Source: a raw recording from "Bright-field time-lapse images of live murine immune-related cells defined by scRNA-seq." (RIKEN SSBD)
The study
The depositors filmed single live mouse cells, then isolated each with an automated cell picker and assigned its type by single-cell RNA sequencing. One set covers three cell lines (T cell, leukemia, hematopoietic progenitor), apparently imaged as a mixture (inferred from the file name); the other covers primary blood CD4+ T, CD8+ T and B cells.

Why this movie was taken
It is one of many recordings collected to pair label-free images of a cell with its sequenced type. This cell was typed as leukemia line. Greyscale bright field, one focal plane, Nikon Ti2-E inverted microscope, 20x objective; brightness is optical contrast and depends on focus, not a reporter. 30 frames, 1 min apart, 0 to 29 min. The field is a 32 x 32 µm crop, enlarged 4x (0.08 µm per pixel as shown), with fixed contrast and no frames dropped or averaged. The crop appears to be re-centred on the cell in each frame (inferred), so travel across the dish cannot be read and surrounding objects may shift. Any other cell in view is of unknown type. No treatment or stimulus is recorded; medium, temperature and substrate are unknown.

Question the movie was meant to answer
What do the shape, outline and visible interior of this cell look like over 29 min, and do they change?

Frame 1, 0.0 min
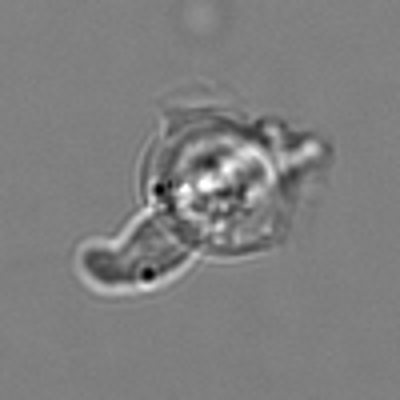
This is a living mouse leukemia-line cell, later typed by its RNA. Blood-lineage cells like this one are typically round, with a large nucleus in scant cytoplasm. An actin-myosin cortex under the membrane sets their outline: contraction builds internal pressure, a weak or detached patch of cortex lets the membrane bulge as a bleb, and actin polymerisation can push out lamellae or pseudopods. With no recorded stimulus, the movie probes how far this outline and interior change on their own in 29 min.

The cell starts strongly asymmetric. Its main body, about 12 µm across, is packed with refractile granules or vesicles that hide any clear nuclear border. A smooth, sparsely granular lobe roughly 8 µm long extends from one side, carrying a dense droplet, possibly lipid. Its clear cytoplasm and rounded tip suit a large bleb or pseudopod, but the faint line across its base leaves open a second, attached cell. On the opposite side are knobbly, partly defocused projections, perhaps a uropod-like tail, small blebs or adherent debris, and thin, pale margins flank the body, probably shallow blebs or lamellae. The defined edges suggest a largely intact membrane. Polarised migration, spontaneous blebbing and early injury all remain possible; whether the lobe flows, retracts or stays fixed should help separate them.

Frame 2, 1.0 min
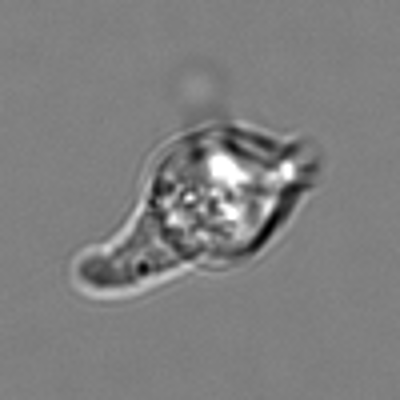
The cell is actively remodelling its cortex, and within a minute it has changed from a round body with side margins into a spindle drawn out along the axis between lobe and tail. The thin, pale flaps flanking the body are gone, so the cell has probably withdrawn shallow lamellae or blebs by actin disassembly and myosin-driven contraction. The body now tapers into the knobbly side, which looks continuous with the cell. This favours a uropod-like tail over loose debris.

The lobe persists with its dense droplet and rounded tip, but it has straightened, and one flank now runs smoothly into the body. That favours a true protrusion, although the line across its base remains and a second, attached cell is not excluded. The granules have rearranged and the body's edges have steeper contrast; thickening by contraction could do this, but so could a focus shift. Polarised motility gains support over passive injury, though net migration cannot be read.

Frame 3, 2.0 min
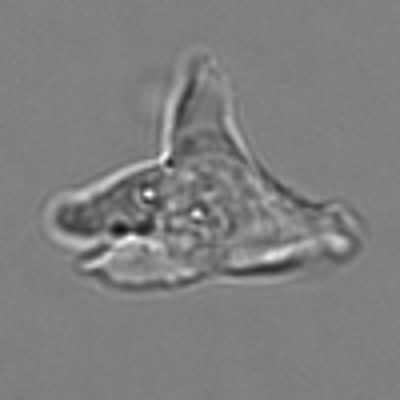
The cell has switched from a compact spindle to a flattened, three-armed shape, so the contraction suggested last minute was brief. A new arm, about 7 µm long, stands between lobe and tail. Actin polymerisation, perhaps with pressure-driven flow, probably pushed it out within a minute. The out-of-focus speck seen near there earlier now lies beside the arm as a separate object, so it was probably loose debris and not the arm's raised tip. A thin sheet with an uneven, ruffle-like margin also spreads beneath the lobe, resembling a lamella.

The body has lost most of its strong refractile contrast and its granules look finer, as expected if it thinned while spreading, though focus may contribute. The edges curve inward between arm and tail, suggesting cortical tension between points that may be adherent.

The lobe's base line is no longer distinct and its cytoplasm grades into the body, weakening the second-cell reading. Competing protrusions with a persistent tail suggest active, motile exploration without a settled front, and argue against early injury.

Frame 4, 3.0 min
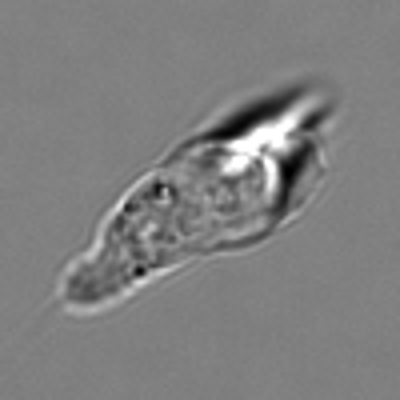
The cell has resolved its three competing arms into a single long axis, about 25 µm end to end, so a dominant polarity has emerged within a minute. The separate middle arm and the ruffled sheet beneath the lobe are gone, either withdrawn or folded into the broad end. There a strongly refractile, blurred ridge rises, probably a thick ruffle or fold lifted above the focal plane, and a thin, lamella-like veil fringes it.

The narrow end, which by its dark droplets is probably the old lobe, trails a fine straight thread at least 5 µm long, resembling a retraction fibre left at an adhesion. Granules crowd toward this end, while a smoother, rounded region ahead may be the nucleus. Leukocytes that crawl this way often carry the nucleus forward of a granule-rich uropod, so my earlier assignment probably needs reversing: the lobe looks like the rear and the knobbly side the front. Travel itself remains unreadable here.

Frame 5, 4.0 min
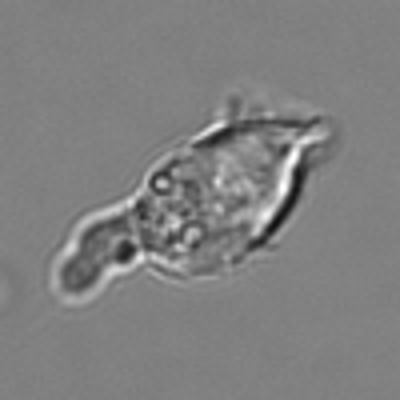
The cell keeps its long axis, still about 25 µm, but has sorted into a swollen body and a narrow rear, probably through cortical contraction around the neck. The lobe is again smooth, with a pinched, knobbed outline and one dense droplet at its base. Granules that reached well into this end a minute ago now sit mostly on the body side of the neck, as if contraction had squeezed them forward. This fits a uropod, with the thread behind it now barely visible. The line across the base has returned, so its disappearance was weaker evidence against a second cell than I suggested; a constriction or fold would also explain it.

At the broad end, the thick ridge has subsided into a sharp edge with a short pointed tip, and the veil has largely gone, consistent with ruffle collapse, though focus contributes. Two ring-like bodies, roughly 2 µm across, are now clear among the granules, probably vacuoles or macropinosomes. At least one occupies a spot already refractile earlier, so new formation is not established.

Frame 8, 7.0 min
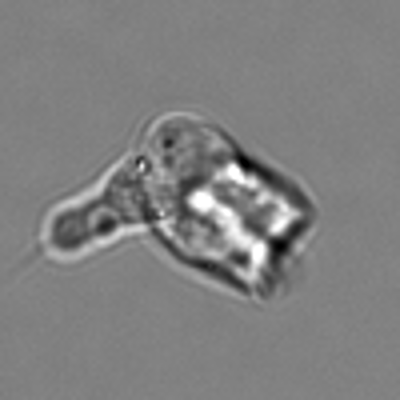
The cell's front is cycling rapidly between spreading and contraction while its rear changes far less. The body first flattened into a broad, fine-grained sheet with ragged ruffles and a thin veil at its far margin, probably actin-driven. Within a minute it drew into a thick, rounded body with ruffles still crowding that side, and then it elongated again along a new direction, bent sharply away from the rear lobe. The intensely refractile ridges there are probably thick folds or ruffles rising out of focus. A smooth, rounded shoulder beside the neck could be a bleb or a flattened part of the body.

The lobe keeps its dense droplet, but its tip has drawn in, from about 6 to 5 µm beyond the droplet, so the rear is shortening slowly while the front remodels. The thread behind it is clearer, as expected of an anchored uropod that steadies a searching front. The neck constriction I described was transient: granules and a ring-like vacuole now occupy a wider neck. That favours one continuous cell, although an edge still crosses the neck and overlap remains possible.

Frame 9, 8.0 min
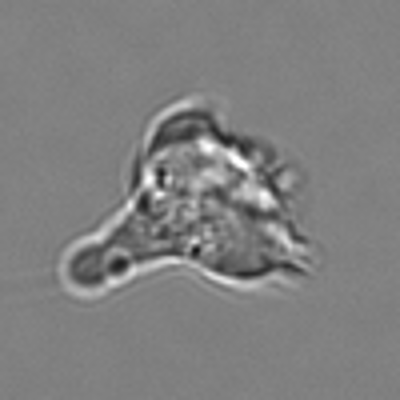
The cell has taken down its thick front folds and spread again into a broad fan, another turn of the spreading and contraction cycle. The intensely refractile ridges have shrunk to a thin, broken band along the far margin, where ragged ruffles and a split, pointed tip remain. Actin disassembly and thinning probably flattened the folds, though focus may exaggerate the loss.

From the shoulder, the cell has pushed out a smooth, almost granule-free cap about 5 µm wide. A sharp arc separates it from the granular cytoplasm, as in a bleb whose membrane has lifted off the cortex, but a clear lamella or fold would look similar.

The neck has widened into a continuous taper, and the edge that crossed it is gone, further favouring one cell. Only the end of the lobe remains a distinct knob, still with its dense droplet. The faint thread leaves it at a new angle, so the rear has probably swung about its attachment.

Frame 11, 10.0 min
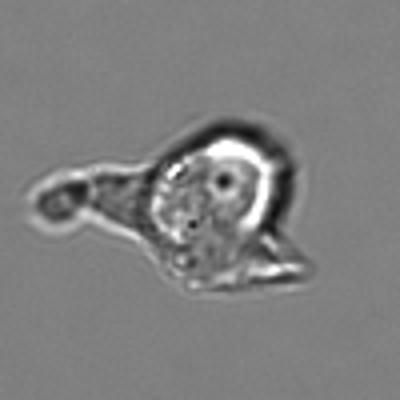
The cell has contracted again, gathering its fan into a thick, domed body while the rear lobe stays extended. The clear cap went first: within a minute granular cytoplasm lay close behind a much thinner clear rim. Cytoplasm probably flowed into it or the cap pulled back, so it was short-lived, but this does not settle bleb versus lamella. The body then rounded up to about 12 µm with an intensely refractile rim, probably through cortical myosin contraction, though focus may exaggerate its height. Most ruffles have gone from that side. Beside the dome the cell has spread a thin, pointed sheet with a thick edge, so the protrusive front has shifted sideways.

Before the rounding, a smooth, rounded region lay ahead of the granules, consistent with a forward nucleus. A dense, haloed droplet or vacuole now sits within the dome. The lobe still shows its own droplet as a blurred dark patch about 4.5 µm from the tip, so the two are probably separate structures. The edge crossing the neck has returned, probably because thick body meets thin rear.

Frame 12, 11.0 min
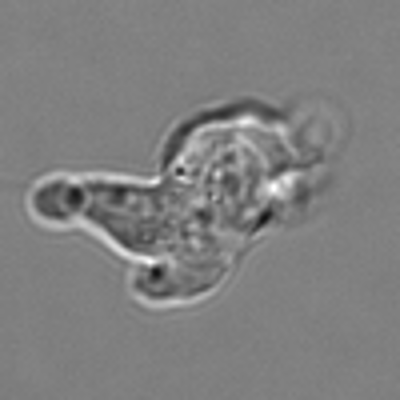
The cell has relaxed its contracted dome and spread again, so the rounding lasted only a minute or so. The body has lost most of its intensely refractile rim, probably by thinning as cortical tension eased, and granules now run without a break from body into neck. The edge across the neck disappeared with the dome, which supports the thick-meets-thin explanation and a single cell.

The cell has also redirected its protrusion. The pointed sheet is gone, withdrawn or folded, and a smooth, granule-poor lobe about 8 µm wide bulges beside the neck, either a broad bleb or a rounded lamella. At the opposite end, a refractile fold and a faint, defocused disc about 4 µm across have appeared, perhaps a bleb raised above the focal plane, although a drifting particle is possible.

The rear knob has barely changed, and its dense droplet is sharp again at its base.

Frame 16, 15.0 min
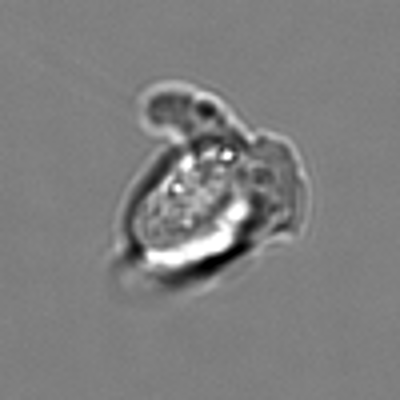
The cell has gone through another spread-and-contract cycle and ends contracted, this time with its rear drawn in too. Within a minute the body thickened and granules cleared from the neck, leaving bright vesicles packed at its base, probably squeezed forward by contraction. The edge across the neck returned with this thickening, again fitting one cell, though overlap is not excluded. The granule-poor side lobe also disappeared.

The front then threw out thin sheets and a broad, defocused veil, probably a raised ruffle. These gave way to a refractile fold, and now a thick ridge along the far side of a compact oval body. A thin, mostly clear lamella about 4 µm wide has spread beside the neck.

The rear has shortened from about 10 to 7 µm and hooked, mostly by losing length between droplet and body. Its faint thread has swung steadily, as if tethered at its far end. A free, blurred speck seen well clear of the cell lacks the rings of the disc that stood at the front. A rounded, sharp-rimmed bulge at the front, partly cut off by the field edge, may be that disc brought nearer to focus, so a bleb or raised fold is likelier than debris.

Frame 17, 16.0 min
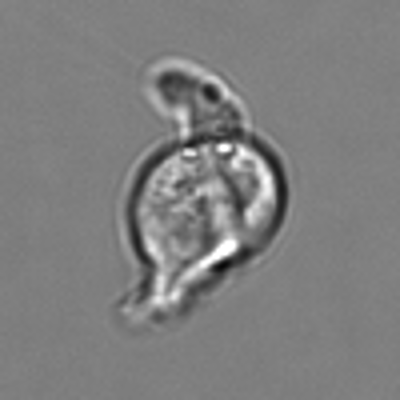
The cell has rounded up again, but by filling out sideways rather than shrinking. The compact oval and the thin lamella beside the neck have become one smooth, swollen body about 12 to 13 µm wide. Cortical tension probably pulled the outline round while cytoplasm moved into the lamella or the sheet was drawn back, which this interval cannot separate. A dark internal line divides the granular side from a clearer region where the lamella had been. It may be a membrane fold or a nuclear edge.

The thick front ridge has shrunk to a short bar running into a knobbly, blurred projection about 4 µm long, where only a faint haze lay before. Ruffles were probably gathered into it, although a focus change could have revealed some of it.

The rear keeps its dense droplet and hooked tip but is slightly less bent. Bright vesicles remain packed just inside the neck, and its edge has sharpened with the rounding, again fitting thick body against thin rear.

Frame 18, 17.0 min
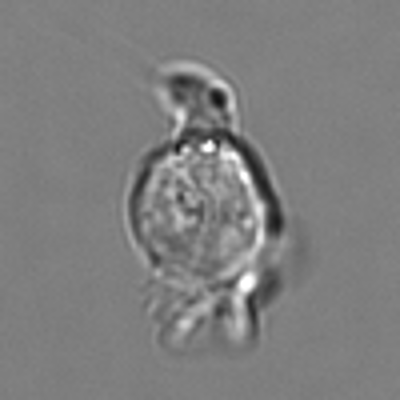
The cell has reopened its front while the body stays rounded at about 12 µm, so protrusion and body rounding are not strictly alternating phases. The thick bar and single knobbly projection have given way to a wider cluster of blurred folds, including two blunt projections about 5 µm long, with one intensely refractile spot at the base of one of them. A faint, defocused veil has also appeared at the adjoining flank. Actin-driven ruffling probably split and spread the gathered front, though rotation of a raised fold could also contribute.

Inside the body, the dark dividing line has gone and fine granular texture now spans the clearer side. That favours a transient membrane fold over a nuclear edge, although a focus change could hide either. Bright vesicles remain packed at the neck, whose edge persists with the thick body.

The rear is slightly shorter and narrower but keeps its hook and dense droplet. Its faint thread still extends from the tip, consistent with a tether.

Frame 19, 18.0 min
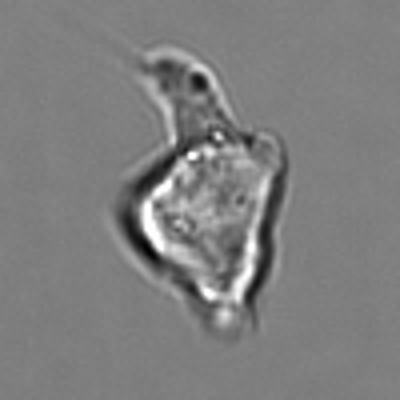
The cell has swung back to contraction at its front while letting out its rear. The two blunt folds and the flank veil have collapsed into one blurred knob about 3 µm across, and the round body has become an angular wedge tapering toward it, with intensely refractile flanks. Cortical tension probably drew the ruffled front together and steepened the sides, though focus may add contrast.

Beside the neck, the cell has pushed out a smooth, nearly granule-free bulge about 3 µm wide. A pressure-driven bleb fits this contraction well, but a small rounded lamella is possible.

The rear has lengthened from about 5 to 8 µm, mostly between its droplet and the body, the same segment that shortened earlier. Its hook has opened and its tip now lines up with the faint thread, as if pulled against a tether. A bright vesicle sits at the neck's edge, which is now less continuous, further favouring one connected cell.

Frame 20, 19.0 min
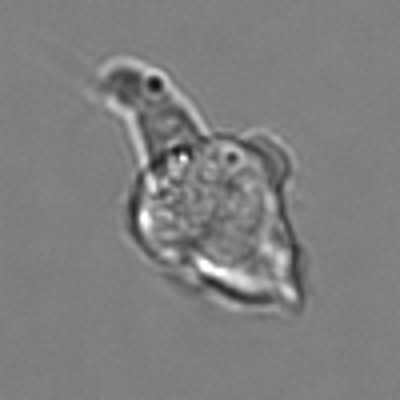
The cell has relaxed the contracted wedge and rounded its body back to about 12 µm, while gathering its front into a new point. The intensely refractile flanks have faded, as expected if cortical tension eased and the sides became less steep, though focus may contribute. The blurred knob is gone. A short pointed corner now lies almost opposite the rear, with a thick ridge, probably a folded ruffle, along the adjoining edge.

The clear bulge beside the neck has broadened to about 5 µm along the flank, and a sharp line now separates it from the granular cytoplasm. Its persistence as tension apparently fell weakens my pressure-driven bleb reading somewhat, so a rounded lamella remains equally possible.

Granular cytoplasm now meets the neck with the edge interrupted beside a bright vesicle, again favouring one cell. A finely textured, rounded area ahead of the coarser granules may be the nucleus. The rear has straightened and lengthened slightly, keeping its droplet and faint thread.

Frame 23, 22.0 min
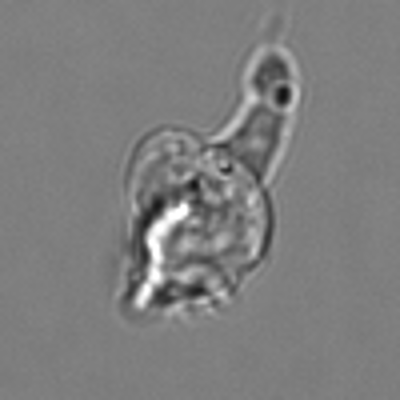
The cell has run through another fold, spread and contract cycle while turning its whole axis. The pointed corner and ridge first became a thick, defocused loop beside a spike, probably a raised ruffle, and the clear bulge by the neck disappeared. Within a minute the front flattened into a fine-grained sheet at least 14 µm wide with a ragged margin, probably actin-driven. Fine threads left its flank, resembling retraction fibres. The cell then drew in again, throwing up a refractile ridge about 9 µm long, probably a fold between the body and a rounded lobe beside the neck. That lobe holds granules and ring-like vesicles, so it is less likely to be a fresh, clear bleb.

The rear swung by over 60°, mostly in one minute. Its thread turned by a similar total but moved first, by about 30° in the minute before the rear turned. That order suits a line pulled to a new angle from a distant tether, with the rear then realigning to it, although the anchor itself is out of view. The rear kept its droplet, lost its hook and lengthened slightly. The neck edge persisted even while the front was spread, so body thickness alone does not explain it.

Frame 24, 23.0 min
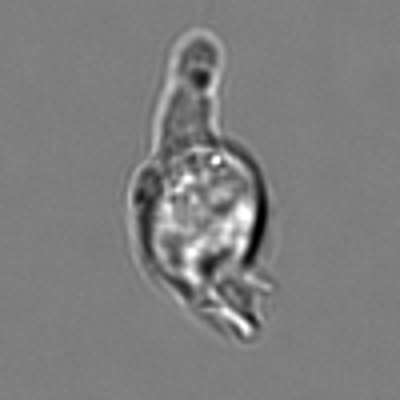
The cell has contracted into a compact oval and realigned front, body and rear on nearly one axis. The 9 µm ridge between body and side lobe is gone, and the lobe has shrunk to a narrow, darker margin along the flank, still holding a dense granule. Cortical tension probably drew the lobe against the body and flattened the fold, although rotation could have hidden part of it. The body is about 11 µm wide with much steeper edges, as expected of thickening, though focus contributes: a ring-like vesicle near the neck now appears as a bright spot.

The broad, ragged front has narrowed to two straight, rib-like projections, about 4.5 and 2 µm long, with thin material between them. They may be folded ruffles seen edge-on or stiff actin-rich spikes.

The rear keeps its length of about 9 µm and the droplet's distance from its tip, so this contraction barely shortened it. Only a short stub of its thread lies inside the field, so whether the thread changed cannot be judged. Fine granules extend past one side of the neck edge, again favouring one continuous cell.

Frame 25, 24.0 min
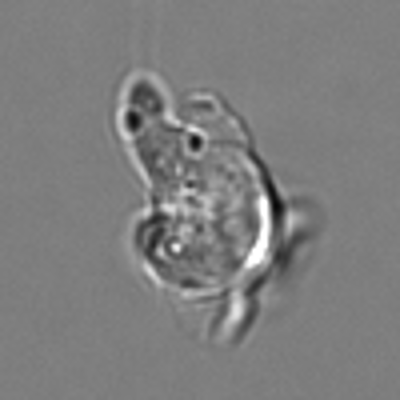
The cell has relaxed from its compact oval, and its body now flows into the rear. The strong internal contrast has given way to fine granules, as expected if the body thinned, though focus contributes. The edge across the neck is gone and granules run through a broad taper, further favouring one cell. Only the last 4 to 5 µm of the rear stays a distinct knob. Its droplet is the same distance from the tip, so the rear's base was absorbed rather than its end shortened.

Beside the neck, the cell has pushed out a thin, nearly granule-free cap about 5 µm wide. A fine line at its base suits either a bleb or a clear lamella. A second dense droplet lies at that junction; it may be the earlier bright vesicle at another focus.

The front's two ribs have become a blurred stalk and a separate flank projection, probably rearranged ruffles, with a refractile ridge between them. Contraction therefore eased unevenly, leaving that flank steep.

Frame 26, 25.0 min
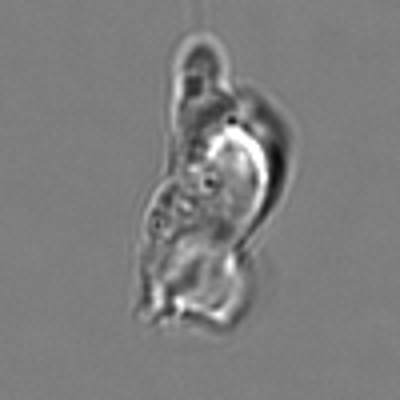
The cell has stretched again, from about 22 to 24 µm, and rebuilt a broad front directly opposite its rear. The blurred stalk and flank projection have given way to a folded sheet about 8 µm wide with a thick, ragged edge. The cell probably spread it by actin polymerisation, though the stalk may have been the same sheet seen folded.

The refractile ridge now curls from the flank around toward the neck, enclosing a smooth, granule-poor oval about 5 by 8 µm. Granules and ring-like vesicles lie beside this oval, which may be the nucleus or a domed part of the body. The clear cap beside the neck has merged into a darker band along the flank, outside the ridge. It probably folded or thickened there, which leaves bleb versus lamella unsettled.

The rear has straightened and its sides have drawn in, yet its droplet stays about 4 µm from the tip. The faint thread has moved with the tip, again fitting a tethered rear.

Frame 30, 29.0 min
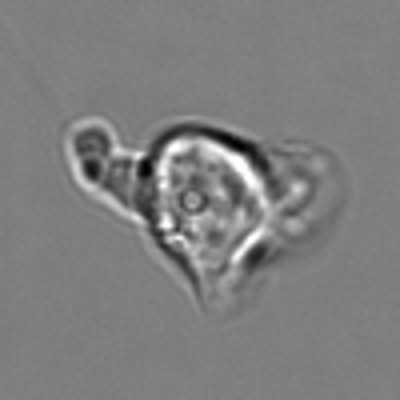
The cell has finished the recording as it began, alternately spreading and contracting its front on a lasting rear. It first flattened a fine-grained sheet beside a thick, rounded dome, contracted into a compact oval, and spread again into a wavy-edged sheet with a spike on one flank. Within the last minute it drew into an angular wedge, probably by cortical contraction. A defocused veil about 7 µm across now stands at its front, probably a raised ruffle or bleb, with a separate pointed tip.

The rear lengthened to about 11 µm, then shortened to about 7 µm and bent, while its thread swung by roughly 40°, again fitting a tether. Its droplet stayed about 4 µm from the tip. The second droplet stayed 4 to 5 µm from the first, so it moved rather little along the rear. Instead the neck shifted past it, leaving it inside a long rear and then back at the neck as the base was taken up. A neck that moves through the cytoplasm, with granules running across while its edge was absent, strongly favours one cell.

Over 29 min, sustained remodelling without visible collapse suggests a viable, motile-like cell; migration remains unreadable.

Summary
A cell of this kind probably shapes itself through the balance between actin polymerisation, which spreads sheets and ruffles, and cortical myosin contraction, which rounds and thickens the body. No label shows either directly.

The cell began with a granular body, a smooth rear lobe and knobbly front projections (0 min). It became a spindle (1 min), put out competing arms (2 min) and settled on one long axis (3 min). The front then repeatedly spread, folded and contracted: thick ridges at 7 min, a broad fan at 8, a dome at 10, a compact oval with a thin side lamella at 15, renewed folds at 22 and a wedge with a raised veil at 29. Spreading and rounding sometimes overlapped (17 min).

The rear lobe lasted throughout, though it bent, swung and changed length. A fine thread, clear from 3 min, resembles a retraction fibre. These features suggest a uropod, and a neck that shifts through granular cytoplasm favours one cell.

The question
Yes, the cell changes continually, often substantially within a minute. Its outline alternates between broad, ragged sheets and compact domes, ovals or wedges, while the narrow rear persists (0, 7, 15, 22 and 29 min). Inside, granules, dense droplets and ring-like vacuoles rearrange, but no nuclear boundary is secure. Its outlined area fluctuates around 240 µm², halo included, without a trend, and it neither rounds up for good nor collapses, so the cell looks viable.

The movie answers the description clearly for outline and partly for interior, because one focal plane mixes thickness with focus. At 12, 21, 26 and 27 min the framing slips by 8 to 10 µm and the field edge cuts or crowds the front. The movie cannot show net migration, the cause of the changes, or whether this behaviour is typical of the leukemia line. Two other leukemia recordings also ruffle: one trails a similar thread opposite its ruffles, while the other stays mostly round at first and later forms a blunt lobe.

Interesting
1. The rear may have two mechanical zones. Its tip segment beyond the droplet shortened from about 6.5 µm (3 min) to 4 µm (11 min) and then stayed near 4 to 5 µm, while the base lengthened and shortened by several micrometres (15, 18 and 29 min). A stiffer or anchored tip is possible; confidence is moderate for the pattern, low for the cause. Imaging F-actin, myosin and ezrin, then inhibiting myosin, would test it.

2. The thread may tether the cell. It turned about 30° in the minute before the rear swung by over 60° (20 to 22 min), as if the rear followed its pull. In T cells with their microtubules disrupted, inhibiting ROCK often leaves the uropod as a long tail attached to the substrate while the front advances (PMC2808253). Confidence is moderate, since the thread's far end was never seen and the crop is re-centred. Uncropped adhesion imaging, cutting the thread, or a non-adhesive surface would test it.

3. The front may behave as an excitable or oscillating actin-myosin system, with phases often lasting only a minute or two. T cells running through collagen cycle about every 100 s (PMC9090490), too fast for this movie to resolve, and the body's contrast here shows no correlation from one minute to the next. Confidence is high for repeated remodelling but low for a true rhythm. Filming every few seconds with actin and membrane markers, in many cells, would measure any period and separate blebs from lamellae.

